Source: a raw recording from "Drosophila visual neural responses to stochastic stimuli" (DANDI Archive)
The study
The authors alter ion channel expression in single neuron types of the motion-detection circuit in the Drosophila optic lobe, and ask how the timing of the inputs to the direction-selective T4 and T5 cells sets the speed tuning of motion detection. Living flies view visual stimuli during two-photon imaging.

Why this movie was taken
It is one of many recordings, from different flies, that measure the responses of Mi1 axons (excitatory medulla inputs to T4) in control flies and in flies with an added channel. This female expresses the bacterial sodium channel NaChBac in Mi1; other files show controls or slowpoke overexpression. There is one panel: GCaMP6f fluorescence, brighter when calcium rises (930 nm excitation). The clip is an excerpt (raw frames 7603-8382 of 11577), 195 frames over 0 to 59.69 s, with 4 raw frames averaged per frame, about 0.31 s apart; times assume the stated 13 Hz (a series header says 3 Hz, taken to be an error). Contrast is fixed; smoothing is 1 px. Frames appear already motion-corrected, which can leave black margins and jumps; bleaching is not corrected. Stripes or uniform flicker are probably stray stimulus light. The stimulus during the clip and the scale are not recorded; orientation may be changed.

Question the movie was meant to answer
Does calcium in NaChBac-expressing Mi1 axons change over time during the visual stimulus session, and if so where, when and how fast?

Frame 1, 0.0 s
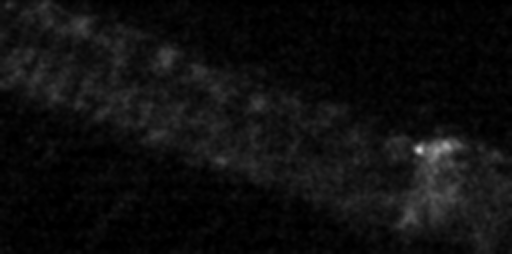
Mi1 neurons repeat once per column across the medulla, each sampling about one point in visual space. From other work, they receive much of their drive from the lamina neuron L1, depolarise when their point brightens, and send cholinergic excitation from their proximal medulla terminals to T4 dendrites. T4 compares this input with differently timed neighbouring inputs, so the duration of an Mi1 response helps set the speeds T4 prefers. NaChBac opens on depolarisation and inactivates slowly, so here it could enlarge or prolong Mi1 depolarisation, and perhaps make it regenerative. GCaMP6f reports the calcium that follows, filtered by the sensor's own decay over hundreds of milliseconds.

At this moment Mi1 calcium appears low along most of the arbor layer, which forms a faint, patchy oblique band, its patches probably individual terminals or branches. One small group of processes near one end stands out, with a compact, intense spot at the layer's edge and weaker signal running across its depth, as expected if one or a few columns are more active than their neighbours. A single frame cannot separate that from stronger sensor expression, a high resting calcium level or better focus; a rise and fall would reveal activity. No response to a stimulus can yet be claimed.

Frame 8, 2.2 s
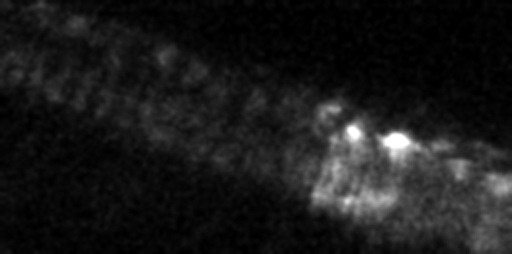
Mi1 calcium is switching on and off in separate local groups. The group that stood out first lost most of its signal within 0.3 s and was near baseline by 0.6 s. This fall rules out fixed high expression or steady resting calcium as its cause, and stable landmarks elsewhere argue against a focus shift. The arbors then stayed quiet until about 1.5 s. By 1.8 s, neighbouring columns nearer the middle of the layer had begun to rise, and by 2.2 s they were intense at one edge, with a weaker band at the other, and less strongly active toward the near end of the layer. Signal across the layer's depth suggests that depolarisation reaches whole columnar arbors, with the edge spots probably being dense branches or terminals.

The rest of the layer stayed low, with a fairly sharp border, as expected if a brightening covers only part of visual space. Spontaneous, NaChBac-driven bursts could look similar. The rise took at most about 0.6 s, but its steepness cannot be credited to NaChBac without controls.

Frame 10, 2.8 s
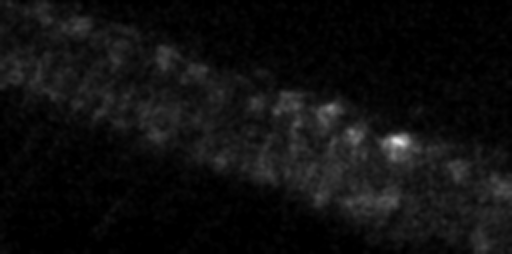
The Mi1 columns that had just fired are now recovering while a weaker response appears next door. By 2.5 s, calcium had fallen sharply across the depth of the active group. At the same time a dense branch just beyond its former border brightened, with diffuse signal beneath it, so the border moved about one column toward the quiet side. By 2.8 s the newcomers too were fading, and only one edge spot remained strongly bright. That spot may outlast its neighbours because it peaked higher, its true peak being hidden by saturation, or because it clears calcium more slowly.

The sideways step would fit a brightening that moves across visual space, or successive stimulation of neighbouring points; spread between the neurons is less likely but not excluded. Most of the fall took about 0.6 s, not far from GCaMP6f's own decay, so the depolarisation probably ended promptly. NaChBac did not hold these columns in a visible, lasting plateau, although a modest prolongation could be hidden by the sensor.

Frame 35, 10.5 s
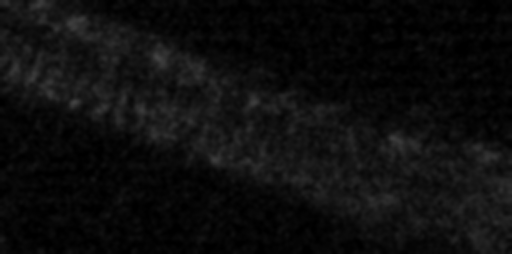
The near-end Mi1 columns are driven several more times, far columns fire once, and then all fall silent together. The dominant edge spot peaked again near 3.4, 4.0, 5.0 and 5.8 s, with clear dips between, and the deep band beneath (deep here means only the side away from the edge branches, as orientation is unknown) rose with it. At 4.0 s a chain of edge branches was active; by 5.2 s columns toward the near end were weaker, while the dominant spot and its neighbour on the middle side were stronger. Neighbouring columns therefore follow partly separate time courses, as expected if each samples its own point of a changing scene.

At 4.3 s two far edge branches and the terminals across from them fired and had faded mostly by 4.6 s, without a matching rise between, which favours patterned input over spread. The dips and renewed peaks mean that slow calcium clearance or one long NaChBac plateau cannot explain the dominant spot's persistence.

By 6.8 s only a weak remnant was left, and these columns stayed near baseline through 10.5 s. The drive probably stopped, as when a scene darkens or a stimulus pauses; NaChBac inactivation could contribute, but a simultaneous stop across columns favours shared input.

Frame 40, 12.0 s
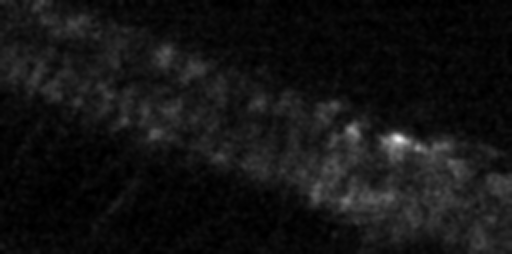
Mi1 columns in the previously active region fire again after about five seconds of near silence, and this time as a group. Through 11.7 s their calcium stayed near baseline, with only the dominant edge spot faintly visible. By 12.0 s that spot, its neighbours on both sides and the deep band beneath had all risen, along with columns toward the near end, while the far part had barely begun to rise. The surroundings stayed dark apart from one faint thin process, which argues against stray stimulus light.

An onset shared across several columns within about 0.3 s favours a common visual drive, probably a brightening over their part of visual space, over slow spread between neurons. Synchronous spontaneous bursting remains possible. The long rest may also have let NaChBac recover from inactivation, adding to the steep rise, but this is a guess. The columns differ in brightness, so the signal gives no clear evidence of an all-or-none response, although sensor level and focus also affect it.

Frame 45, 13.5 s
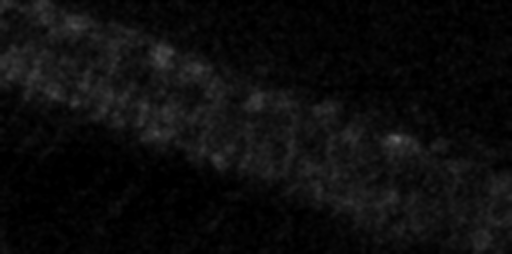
The Mi1 volley peaks, recruits more columns and ends within about a second. By 12.3 s calcium had risen steeply through the near group, which now extended toward the middle of the layer. A separate site in the far part also fired, with an intense edge branch and deep terminals across from it, while the columns between rose much less. That gap argues against spread from neighbour to neighbour and favours a patterned visual drive. Uneven NaChBac or sensor expression could also contribute.

A thin process outside the layer, already faint at 12.0 s, brightened and faded along with the volley. It is one of a row of such processes leaving the layer only on the side away from the edge branches. Mi1 cells run from the distal medulla to M10 (PMC6338461), so these may be their incoming axons, in which case the side called deep here would actually be the distal one.

Both groups lost about half their signal by 12.6 s and most of it by 12.9 s, leaving a dim dominant spot at 13.5 s. This decay is close to the sensor's own, so NaChBac again sustains no obvious plateau, although saturation hides the peak.

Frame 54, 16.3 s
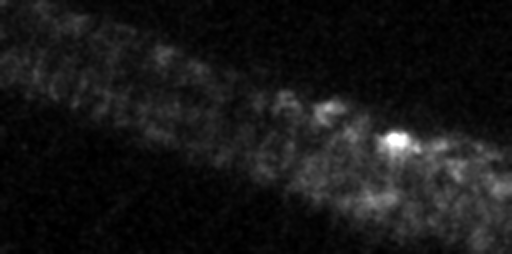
The near-end Mi1 columns now give three responses after the volley, each recruiting a different mix. At 13.8 s the dominant branch, the column beside it toward the near end and the deep band beneath fired briefly, while the middle-side neighbours stayed near baseline; this had largely faded by 14.2 s. The second response, at 14.8 s, also took in the middle-side neighbours, and the group dimmed by 15.4 s. Calcium then rose again through 16.0 and 16.3 s, when the dominant branch is near its peak. The far columns, which fired in the earlier volley, stayed low, so the drive is again local, probably a brightening that fluctuates over one part of visual space.

Fine processes descending from the dominant branch also brighten, supporting the idea that edge and deep signals belong to the same columnar arbors. Responses of differing size in the neighbours suggest graded rather than all-or-none depolarisation. The group responds again about every second or so, so any NaChBac inactivation does not silence it, although weaker input and partial inactivation could both explain why the neighbours' responses are smaller than in the volley.

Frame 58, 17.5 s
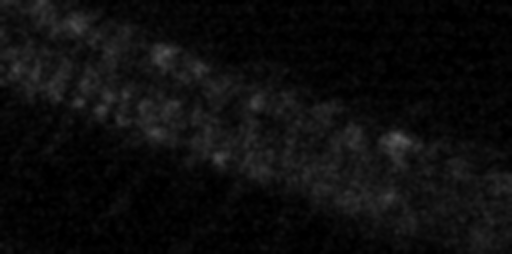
The near-end Mi1 columns hold this latest response for roughly another half second, then shut off together. The dominant edge branch was already near its peak at 16.3 s, whereas the branch beside it on the middle side brightened only by 16.6 s and stayed up at 16.9 s, while the dominant branch's bright core shrank slightly. These staggered peaks again fit columns sampling different points of a changing scene.

By 17.2 s calcium had dropped across edge branches and deep terminals alike, and by 17.5 s only a dim dominant branch remained. A steady signal followed by such a fast fall suggests that depolarisation was maintained, or renewed, until about 16.9 s, rather than being stretched out by sensor decay. Lasting visual drive could do this, and NaChBac could help, but the shared ending favours withdrawal of a common input, perhaps local darkening. The far columns changed little, which argues against a global cause such as a focus shift.

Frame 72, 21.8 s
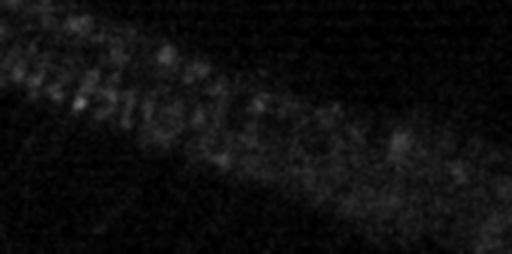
A single far-part Mi1 site fires alone, and stays on for about a second, while the formerly active near-end columns rest. After 17.5 s the dominant near-end branch sank to baseline and has stayed there, so the response there ended without a visible NaChBac-driven rebound. In the far part, a compact swelling at the deep edge was only faintly visible at 20.3 s, intense by 20.6 s, and still held about three quarters of that signal at 21.5 s; most of it was lost by 21.8 s. A fainter signal spread from it into the layer, as expected for a terminal or axonal swelling and the arbor attached to it.

The steady second followed by a fall within 0.3 s is not sensor decay, so this site was kept depolarised or fired repeatedly. That is what a NaChBac plateau could look like, although the plateaus typical of other neurons are described only as longer than 100 ms (PMC12487611), and a lasting small brightening over one column would also fit. The rest of the arbor may lie outside the focal plane. A focus shift is an unlikely cause, since neighbouring processes held their position and changed little.

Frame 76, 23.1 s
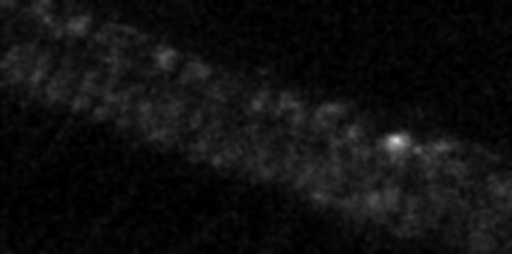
The near-end Mi1 columns fire a new, strong volley after about four seconds of rest, while the far terminal that had just fired returns to baseline. From near baseline at 21.8 s, the dominant edge branch, neighbours on both sides and the deep terminal band were all intense by 22.2 s, with connecting processes lit between them, so depolarisation again spans whole columnar arbors. The far part stayed low, so a general focus shift is unlikely; a local brightening is the likeliest drive, though rest could also have restored NaChBac availability.

Neighbours and deep terminals lost at most about a third of their signal by 22.5 s and little more by 22.8 s, when an edge branch farther toward the middle had brightened, with a thin process faintly visible beneath it. Most then fell within 0.3 s, leaving the dominant branch still raised at 23.1 s. The delayed, sudden fall suggests that drive continued or shifted for about 0.6 s and then stopped; NaChBac could have helped to hold this phase, which lasted longer than in the volley at 12.3 s.

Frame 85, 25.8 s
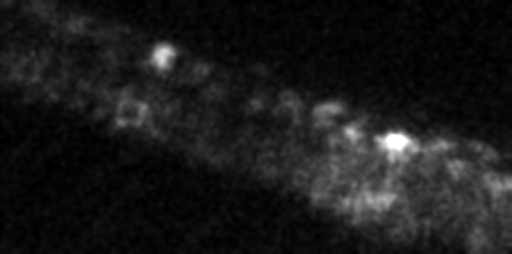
The near-end Mi1 columns fire three more times, and the last time a far column joins them. By 23.4 s the dominant branch, its neighbours and the deep terminals had brightened again, only about 0.3 s after nearing baseline, so a long rest and NaChBac recovery are not required for a group response. They dimmed by 24.0 s, and at 24.3 s the dominant branch rose again, with only modest responses in its neighbours, before fading by 24.9 s. Separate peaks with a dip between suggest renewed drive, from local visual input, rather than one NaChBac-sustained depolarisation or sensor decay.

From 25.5 s the near group fires again, and by 25.8 s it is strongly active across the layer's depth. In the far part, one edge branch and a ring-shaped terminal directly across the layer light up in step, each near half its peak at 25.5 s, probably one Mi1 arbor whose deep branches encircle the column's core. The columns between respond far less, which again favours patterned visual input over neighbour-to-neighbour spread. This volley is stronger than the one at 23.4 s; a larger brightening or longer recovery could explain that.

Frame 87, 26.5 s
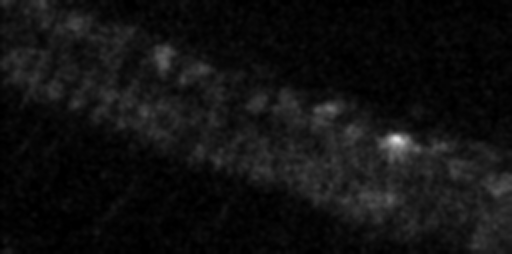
The Mi1 volley is ending, column by column and then together. In the far column, the edge branch and the ring-shaped deep terminal decay in step, each keeping about two fifths of its peak at 26.2 s and only about a sixth or less at 26.5 s. Rising and falling together strengthens the idea that they belong to one Mi1 arbor, whose compartments clear calcium at similar rates.

Meanwhile the two edge branches on the middle side of the near group brightened further, and the dominant branch stayed saturated with fine processes descending beneath it. Drive to these columns therefore probably outlasted that to the far column, as expected for a patterned stimulus whose local brightness changes at different moments.

By 26.5 s calcium had dropped in edge branches and the deep band alike, leaving mainly a shrunken dominant core. Such a shared fall in about 0.3 s favours withdrawal of common input. NaChBac again sustains no obvious plateau, but the dominant branch's hidden peak leaves modest prolongation possible.

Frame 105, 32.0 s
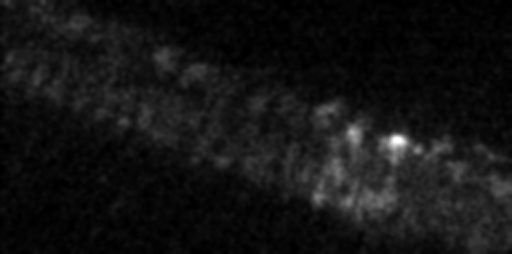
The near-end Mi1 columns rest for more than four seconds, then fire together again. One last weak response appeared at 26.8 s in the column beside the dominant one, toward the near end. By 27.4 s the dominant branch had lost most of its calcium, and it stayed near baseline from 28.3 to 31.1 s with no clear rebound. By 32.0 s that branch, its neighbour on the middle side and the deep terminals were strongly active, with a thin process running from the dominant branch toward the deep band, as expected for whole columnar arbors. The far part changed little.

Group onsets at about 2, 12, 22 and 32 s, the last three after four to five seconds of quiet, now suggest a repeating cycle of roughly 10 s. This probably reflects alternating stimulus and blank periods, so the shared shut-offs that I attributed to local darkening more likely mark the end of a stimulus period. Rhythmic bursting paced by NaChBac recovery is possible, but the renewed responses within each active period make it less likely.

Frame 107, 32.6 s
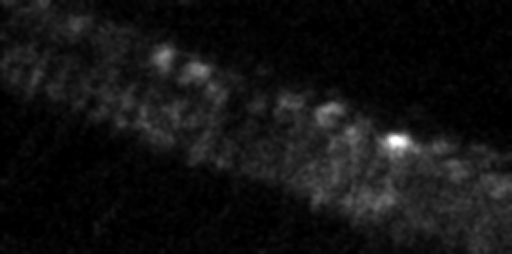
The Mi1 volley spreads to more columns, peaks and declines within about 0.6 s. By 32.3 s calcium had risen further in the dominant branch, strongly in the curved edge branch on its middle side, and in columns toward the near end. A row of far edge branches and the deep terminals across from them joined at the same time, while the columns between the two groups stayed comparatively quiet. That gap again favours patterned visual drive over neighbour-to-neighbour spread.

By 32.6 s most arbors had dimmed together, leaving far edge branches partly raised and the dominant branch saturated but smaller. The drive was therefore probably brief, with sensor decay or hidden saturation covering any modest NaChBac prolongation.

This near-then-far sequence closely repeats the volley at 12.0 to 12.6 s, about 20 s earlier, whereas the volley at 22.2 s spared the far part. The active periods therefore do not all carry the same pattern; perhaps a stimulus sequence recurs every 20 s, though two matches cannot establish that.

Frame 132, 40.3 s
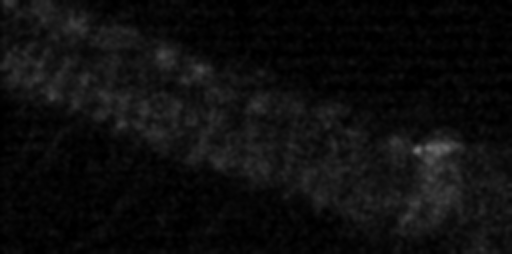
The Mi1 columns fire repeatedly for several more seconds, rest together, and then a single column fires during the quiet period. After 32.6 s the dominant branch rose again at 33.2, 34.2, about 35.2, 36.0 and 36.6 s, with dips between, so the "brief" drive at 32.6 s was only the first of a series. Middle edge branches followed their own time courses, and at 36.0 s a far edge branch and its deep terminals fired once more. Such separate pulses point to renewed, patterned input rather than one NaChBac-sustained depolarisation. By 37.8 s nearly all columns were at baseline, which supports the roughly 10 s cycle.

Within 0.3 s, at 40.0 s, one edge branch just beyond the dominant column, toward the near end, brightened with diffuse signal beneath it reaching the deep edge, as expected for one whole columnar arbor; it is already fading at 40.3 s. The dominant column stayed quiet. The active pattern closely matches that at 0.0 s, so this is probably the same column. Like the isolated far terminal near 21 s, the event falls outside the group response, so it may be spontaneous. NaChBac could make such firing easier, but a small visual input remains possible, and controls would be needed.

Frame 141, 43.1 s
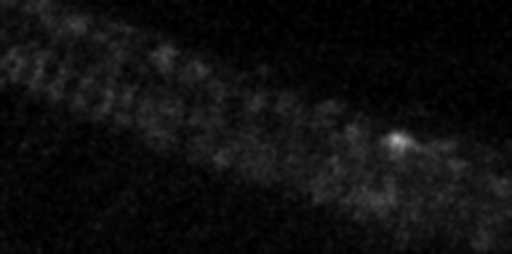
The Mi1 columns rest, then fire the next group volley on schedule. The lone column active at 40.3 s had lost about half its calcium by 40.6 s and was near baseline by 40.9 s, and the layer was quiet through 41.8 s. By 42.2 s the dominant branch was saturated, with its middle-side neighbours, their descending processes and the deep terminals lit together, again as whole columnar arbors. By 42.5 s another edge branch farther toward the middle had joined; by 43.1 s the dominant branch was the main one still raised, so NaChBac again leaves no obvious group plateau.

This onset, after those near 2, 12, 22 and 32 s, strengthens the 10 s cycle. The far part stayed low, as at the 2 and 22 s onsets but unlike 12 and 32 s. Two patterns might alternate, but far columns also fired well after onset, at 4.3, 25.8 and 36.0 s, so the scene may simply differ from one period to the next. The lone column that fired at 40 s was also active at 0 s, so it may be unusually excitable or receive its own occasional input, whereas the event near 21 s was elsewhere.

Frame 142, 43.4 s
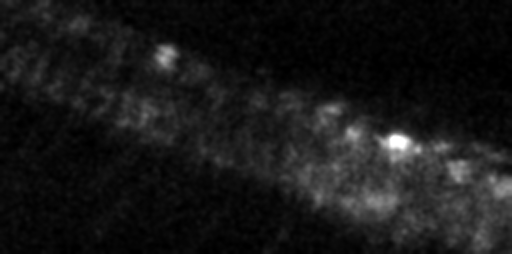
The near-end Mi1 columns fire a second time, about 1.2 s after their onset volley. Within one 0.3 s step the dominant branch has gone from a fading remnant to saturation, while edge branches on both sides and the deep terminals have risen moderately, so the drive again reaches several columns across their depth. A far edge branch has brightened too, while the columns between changed less, which fits patterned visual input better than spread between neighbours.

The timing is informative: after the volleys at 2.2 and 22.2 s, the near-end columns likewise fired again about 1.2 s later, so part of the stimulus may recur. The far branch, however, fires now but stayed quiet at 3.4 and 23.4 s, so the whole pattern does not repeat. The prompt second response makes bursting paced by slow NaChBac recovery less likely and shows that any inactivation left the neurons excitable. The smaller neighbour response could reflect weaker input, partial inactivation or adaptation.

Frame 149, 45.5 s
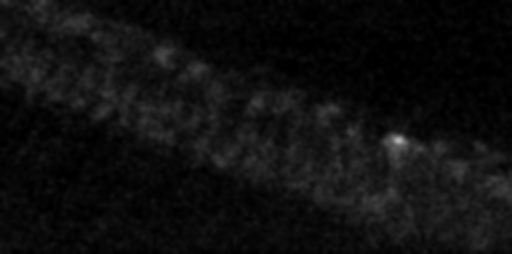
The near-end Mi1 columns fire a third time in this active period and then wind down. By 44.0 s calcium from the second response had fallen in neighbours and deep terminals. Within the next 0.3 s the dominant branch saturated again, with fine processes descending beneath it and a partly ring-shaped deep terminal below.

The mix of columns changed: two edge branches farther toward the middle, one with a thin process beneath it, were now stronger than at 43.4 s, whereas the nearest middle-side neighbour and the far branch were weaker. Such reshuffling fits a changing visual pattern sampled column by column better than a burst shared by the whole group.

Most columns had dimmed by 44.9 s, although the column beside the dominant one, toward the near end, fired once more then, and the dominant branch faded by 45.5 s, much as it did by 25.2 s. If the sequence does recur every 20 s, a strong volley should follow near 45.8 s. The dominant branch's slower decline could reflect weaker continued drive, NaChBac or slow calcium clearance.

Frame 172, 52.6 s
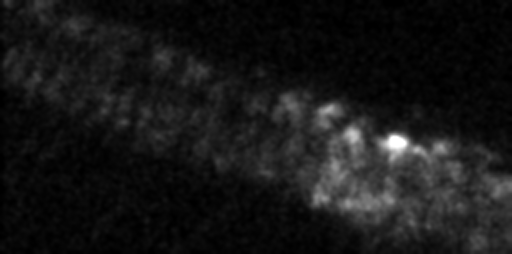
The near-end Mi1 columns fire again at 45.8 s, finish their active period, rest for several seconds, then fire anew as a group. The 45.8 s volley lit the dominant branch, neighbours on both sides and the deep terminals, as predicted from 20 s earlier, but the far column that had joined at 25.8 s stayed quiet, so a 20 s repeat is at best partial. The dominant branch stayed raised through 47.1 s, dropped within 0.3 s and was near baseline by 48.3 s. The near group then stayed low through 51.7 s, with no visible NaChBac-driven plateau or rebound.

The new onset was staggered: at 52.0 s the dominant branch and the column toward the near end had risen while middle-side neighbours were still at baseline, and these joined by 52.3 s. Such an order fits a brightening that reaches neighbouring points in turn. By 52.6 s edge branches, descending processes and the deep band are active together, as expected for whole columnar arbors. This onset fits the 10 s cycle, which probably reflects repeated stimulus periods. The far part is still low 0.6 s after onset, whereas it peaked about 0.3 s after the 12 and 32 s onsets, so a strict alternation of patterns is unlikely.

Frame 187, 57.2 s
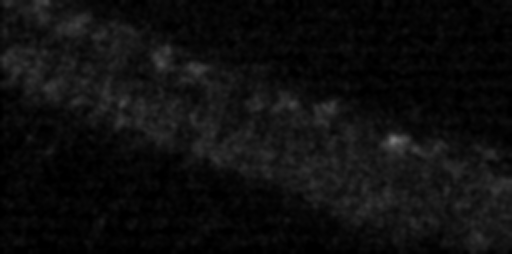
The near-end Mi1 columns fire several more times, then fall silent together. The volley peaked near 52.9 s, most neighbours had dimmed by 53.5 s, and the dominant branch saturated again at 54.2 s with the edge branch toward the middle. At 54.8 s the dominant branch was weaker while two small branches on its near-end side stood out, and by 55.7 s it was saturated again with the deep terminals raised. This reshuffling fits columns sampling a changing scene. By 56.6 s most had dimmed, but a last, smaller group response followed at 56.9 s, and by 57.2 s most of its signal was gone, ending an active period of about five seconds, as the 10 s cycle predicts.

At 54.2 s one column farther away lit from edge branch along a thin process to a deep terminal, probably one Mi1 arbor, although tissue movement may have brought it into focus.

The exact 20 s recurrence I proposed now looks doubtful: these columns were bright at 16.6 s but had largely dimmed at 36.3 and 56.6 s, and the far columns that fired near 12 and 32 s gave no volley in this whole active period.

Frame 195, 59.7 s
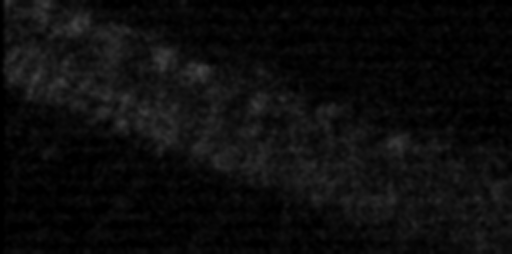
The near-end Mi1 columns complete their return to rest, with no new group response. Calcium in the dominant edge branch fell to nearly its resting level between 57.2 and 57.5 s and had reached it by 57.8 s; from then to 59.7 s the branch stayed little brighter than resting branches elsewhere. The near-end neighbours and deep terminals dimmed on the same schedule, so they still held some calcium at 57.2 s. The far part stayed near its usual level, which argues against bleaching or a general loss of focus.

Such a fast, shared fall suggests that the drive had ended just before 57.2 s and that residual calcium was cleared within about half a second, close to the sensor's own decay. A lingering NaChBac current would be expected to leave a tail, plateau or rebound, and none is visible.

This quiet fits the rest phase of the roughly 10 s cycle, whose next onset, near 62 s, falls after the clip. Mi1 calcium therefore clearly changes column by column, within about 0.3 to 0.6 s at group onsets, but whether NaChBac alters that timing needs the control flies and the stimulus record.

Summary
Mi1 neurons repeat across medulla columns, and from other work they carry brightening signals to T4 dendrites. Here calcium in NaChBac-expressing arbors switched on and off by column. Group responses began near 2, 12, 22, 32, 42 and 52 s, each followed by about five seconds of repeated responses and a similar rest. The same 10 s period appears in other flies of the study, including one with slowpoke and, more weakly, one of two controls, so it almost certainly reflects alternating stimulus and blank periods rather than NaChBac bursting. Within active periods neighbouring columns rose and fell at partly separate times, as expected if each samples its own point of a changing scene. Edge branches and the terminals across the layer rose and fell together, so depolarisation probably reached whole arbors. Far columns fired at 4.3, 12.3, 25.8, 32.3, 36.0 and 43.4 s while those between responded less, which argues against spread between neighbours. Isolated sites also fired during rests, at 0.0, 20.6 and 40.0 s. The last group response came at 56.9 s, and the layer was at rest from 57.8 s.

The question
Yes, calcium changes, and the movie answers where and when clearly but how fast only partly. The strongest changes are in near-end columns, especially one dominant edge branch, which is saturated at 25.8 s but weak at 13.5 and 59.7 s. Group onsets rise within about 0.3 to 0.6 s. After the 12.3 s volley about half the signal was left at 0.3 s and an eighth to a quarter at 0.6 s, close to GCaMP6f's own decay; after the 22.2 s volley the fall was delayed by about 0.6 s. Frame averaging and saturation hide faster kinetics and peak size. No lasting group plateau appears, but modest prolongation by NaChBac cannot be judged without matched controls and the stimulus record.

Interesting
1. One column dominates and often seems to fade last (43.1 s). At that moment it kept about a third of its clipped peak, as did its near-end neighbour, against a fifth in the middle-side neighbour, so part of the lag may only reflect its brightness. It may receive stronger drive, or express more NaChBac or sensor. Mapping receptive fields, measuring channel level per cell and imaging below saturation would separate these.

2. One column beside the dominant one fired alone at both 0.0 and 40.0 s, each time in a rest about 2 s before a group onset. Spontaneous, NaChBac-assisted firing is possible, as is an occasional visual input; my confidence is low. Recording in darkness, in control and NaChBac flies, would test it.

3. A far site switched on at 20.6 s during a rest, held about three quarters of its signal for almost a second, then shut off within 0.3 s. This is the clip's best candidate for a channel-driven plateau. NaChBac often produces plateaus longer than 100 ms but can also lower excitability, as in Kenyon cells (PMC12487611), and a lasting local input would look the same. Voltage imaging of single Mi1 cells with and without the channel could decide.

